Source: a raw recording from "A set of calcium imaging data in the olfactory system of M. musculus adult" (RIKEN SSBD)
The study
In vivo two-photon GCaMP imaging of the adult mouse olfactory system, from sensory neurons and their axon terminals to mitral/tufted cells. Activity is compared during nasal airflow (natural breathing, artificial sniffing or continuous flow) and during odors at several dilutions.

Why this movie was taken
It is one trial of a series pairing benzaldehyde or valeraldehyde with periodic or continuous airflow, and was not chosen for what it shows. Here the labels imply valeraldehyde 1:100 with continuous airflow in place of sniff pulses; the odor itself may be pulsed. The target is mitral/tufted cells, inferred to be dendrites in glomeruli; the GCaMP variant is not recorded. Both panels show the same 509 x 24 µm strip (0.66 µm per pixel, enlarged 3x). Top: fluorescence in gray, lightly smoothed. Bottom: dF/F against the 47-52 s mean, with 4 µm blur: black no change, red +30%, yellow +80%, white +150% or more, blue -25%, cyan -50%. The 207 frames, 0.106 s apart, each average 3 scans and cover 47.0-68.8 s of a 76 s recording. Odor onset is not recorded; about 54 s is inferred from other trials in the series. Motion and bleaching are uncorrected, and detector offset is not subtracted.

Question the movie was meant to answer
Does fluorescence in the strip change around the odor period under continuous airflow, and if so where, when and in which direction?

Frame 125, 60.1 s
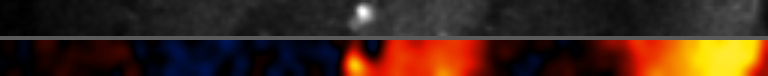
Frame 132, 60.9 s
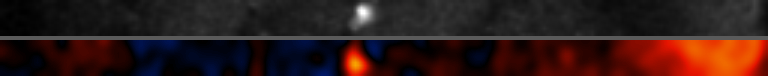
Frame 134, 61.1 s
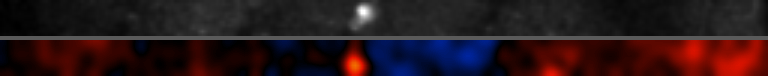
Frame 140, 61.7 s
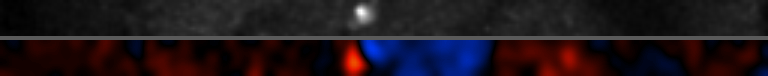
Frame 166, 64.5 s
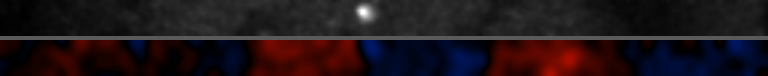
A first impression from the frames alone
After odor, the strip briefly becomes a low-amplitude negative of its odor map. The frames at about 63.2-63.7 s show alternating signs. The three stretches excited by odor (weakest, beside the bright body, far end) are all at or below baseline. The three stretches between and outside them (outer flank, both neighbours) are all raised. The notes treat the undershoot and rebounds separately; together they form an orderly inversion along glomerular borders. Inference: history-dependent reversal of tonic drive, such as release from lateral inhibition, receptor off-responses, or afterhyperpolarization of active tufts. Known alternatives for the low half are activity-linked blood-volume absorption and GCaMP quenching by acidification. Neither readily explains neighbours rising above their pre-odor level. The inversion is imperfect: far-end tufts respond at least as strongly but undershoot less and later.

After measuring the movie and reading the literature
After one odor, activity map partly flips sign
For a few seconds after valeraldehyde ended, in both trials opened, a strongly excited patch of mouse olfactory bulb dipped slightly below its starting brightness while three quiet or suppressed patches rose above theirs, a partial reversal that was not the inverse pattern in four benzaldehyde trials and is of a kind already published.

Two needed tests are missing: no blank trial and no calcium-insensitive channel exist among the movies. A third, a second odor, could be run and came out against a general rule: 0 of 4 benzaldehyde movies show an inverse after-map (column r +0.18 to +0.56).

With valeraldehyde the partial reversal is real. Odor excites the main stretch (+180%), the far end (+337%) and weakly a third stretch (+12%), mildly suppresses the outer flank and left neighbour (-10, -8%) and leaves the right neighbour unchanged. At 62-65 s the outer flank, left and right neighbours are raised by 13, 13 and 27%, the main stretch is at -7%, the far end at -8% and the weak stretch at baseline. The three rises occur in 2 of 2 trials and survive removal of pre-odor slope; the main dip occurs in 2 of 2 but is small in 85 (-3%). The far-end and weak-stretch dips do not survive slope removal in both trials. As a whole-map inversion it is supported in 84 (circular-shift p 0.003) and marginal in 85 (p 0.052; stretches p 0.12). It is not synchronous: just after offset only 3 of 6 stretches oppose their odor sign. Only the low half is brief.

Benzaldehyde shows both sides. Under continuous flow all six stretches are below baseline at 61.1-62 s in 2 of 2 trials, so undershoot follows drive and depends on odor. Later the far end, which was excited, is raised by 41-44%, and the right neighbour, also excited, by about 20%. Under periodic flow the main stretch is excited by odor and still higher afterwards. The right neighbour is late-raised in 6 of 6 movies, 5 of 6 after slope removal, regardless of its odor response.

What is seen is therefore a set of stretch-specific aftereffects whose sum resembles a negative for one odor. Why they occur is untested. Rebound from lateral inhibition would suit the two suppressed neighbours but not the right one, which rose most without being suppressed; receptor off-responses are equally possible. In 2 of 2 periodic trials the right neighbour's sniff-locked amplitude grew about fourfold after odor, which suggests neural excitability there, though in another condition. Averaging and blur could not make the pattern; the short baseline could shift the weaker parts of it.

The kind of finding is published. PMC13066794 reports anticorrelated ON and OFF patterns in mouse mitral/tufted glomerular dendrites, an 'inverted odor afterimage'. What is left here is one odor that fits and one that does not, in a single strip. The source paper could not be read.

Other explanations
Probabilities are for the main cause of the valeraldehyde rises; none could be tested directly.

1. Rebound or release from lateral inhibition (0.35). For: outer flank and left neighbour were suppressed 7-10% in 2 of 2 trials, then rose. Against: the right neighbour was not suppressed yet rose most.

2. Receptor-neuron off-response or odor clearance (0.3). For: stretch- and odor-specific signs. Against: nothing measured; no sensory-neuron recording.

3. Feedback or general state change at odor end (0.15). Against: opposite signs in adjacent stretches.

4. Blood volume, pH or other calcium-insensitive change (0.1 for rises, 0.25 for part of the dips). Against: it does not readily raise neighbours; not excluded without a co-label.

5. Focus shift or drift (0.07). For: a persistent shift of about 1 px after odor in the continuous trials. Against: registration, edge jitter and a different odor's pattern in the strip.

6. Slow baseline drift (0.03 for the rises at 62-65 s, larger for the far-end and weak-stretch dips, which do not survive detrending in both trials).

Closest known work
Nearest opened: PMC13066794 (passages), 'Conserved post-odor dynamics in the olfactory systems of mice and locusts'. Same: two-photon GCaMP6f imaging of mitral/tufted dendrites in mouse glomeruli; ON and OFF vectors anticorrelated (median angle 123.8 degrees, n = 28), called an inverted odor afterimage lasting seconds or longer; suppression of ON glomeruli during OFF and the reverse. Differs: hundreds of glomeruli, 5-s odors, other odors; here six stretches, artificial airflow, inversion with valeraldehyde only. Left as new: at most the exception, that is benzaldehyde after-patterns that are not inverse, and a right neighbour that rises after both odors.

PMC6397952 (opened, passages): mitral/tufted cells selective for concentration decrements; no map inversion in the passages read.
PMC8127944 (opened, passages): cites excitatory rebound in tufted cells after inhibition; offset maps not analysed in the passages read.
PMC3578271 (not opened): juxtaglomerular neurons code odor offset.
PMC5719977 (not opened): history-dependent mitral responses on odor backgrounds.

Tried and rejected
- Plain column correlations (-0.69, -0.53) ignore neighbouring columns' dependence; replaced by circular shifts.
- Broad fast-fluctuation measure is contaminated by odor edges; replaced for periodic trials by a 0.6-s band amplitude. That amplitude rose after odor in the right neighbour and main, but fell in weak, left neighbour and far end at 62-65.5 s.
- Bright-body brightness as focus control: peak saturated.
- Whole-window registration gave a false vertical shift during odor, because its window included the responding stretch; the bright-body centroid was used instead.
- Could the processing create it? Averaging three scans and 4-µm blur cannot reverse signs across stretches tens of µm wide; an unsubtracted offset or wrong black level scales sizes, not signs. The 47-52 s baseline can: an unusual baseline shifts a stretch up or down, and it matters for far end, weak stretch and the late right neighbour in 84. The clip stops at 68.8 s, so full recovery is not seen.
- Side lead, not pursued: after benzaldehyde, main is -36% with continuous but +82, +87% with periodic airflow (2 trials each).

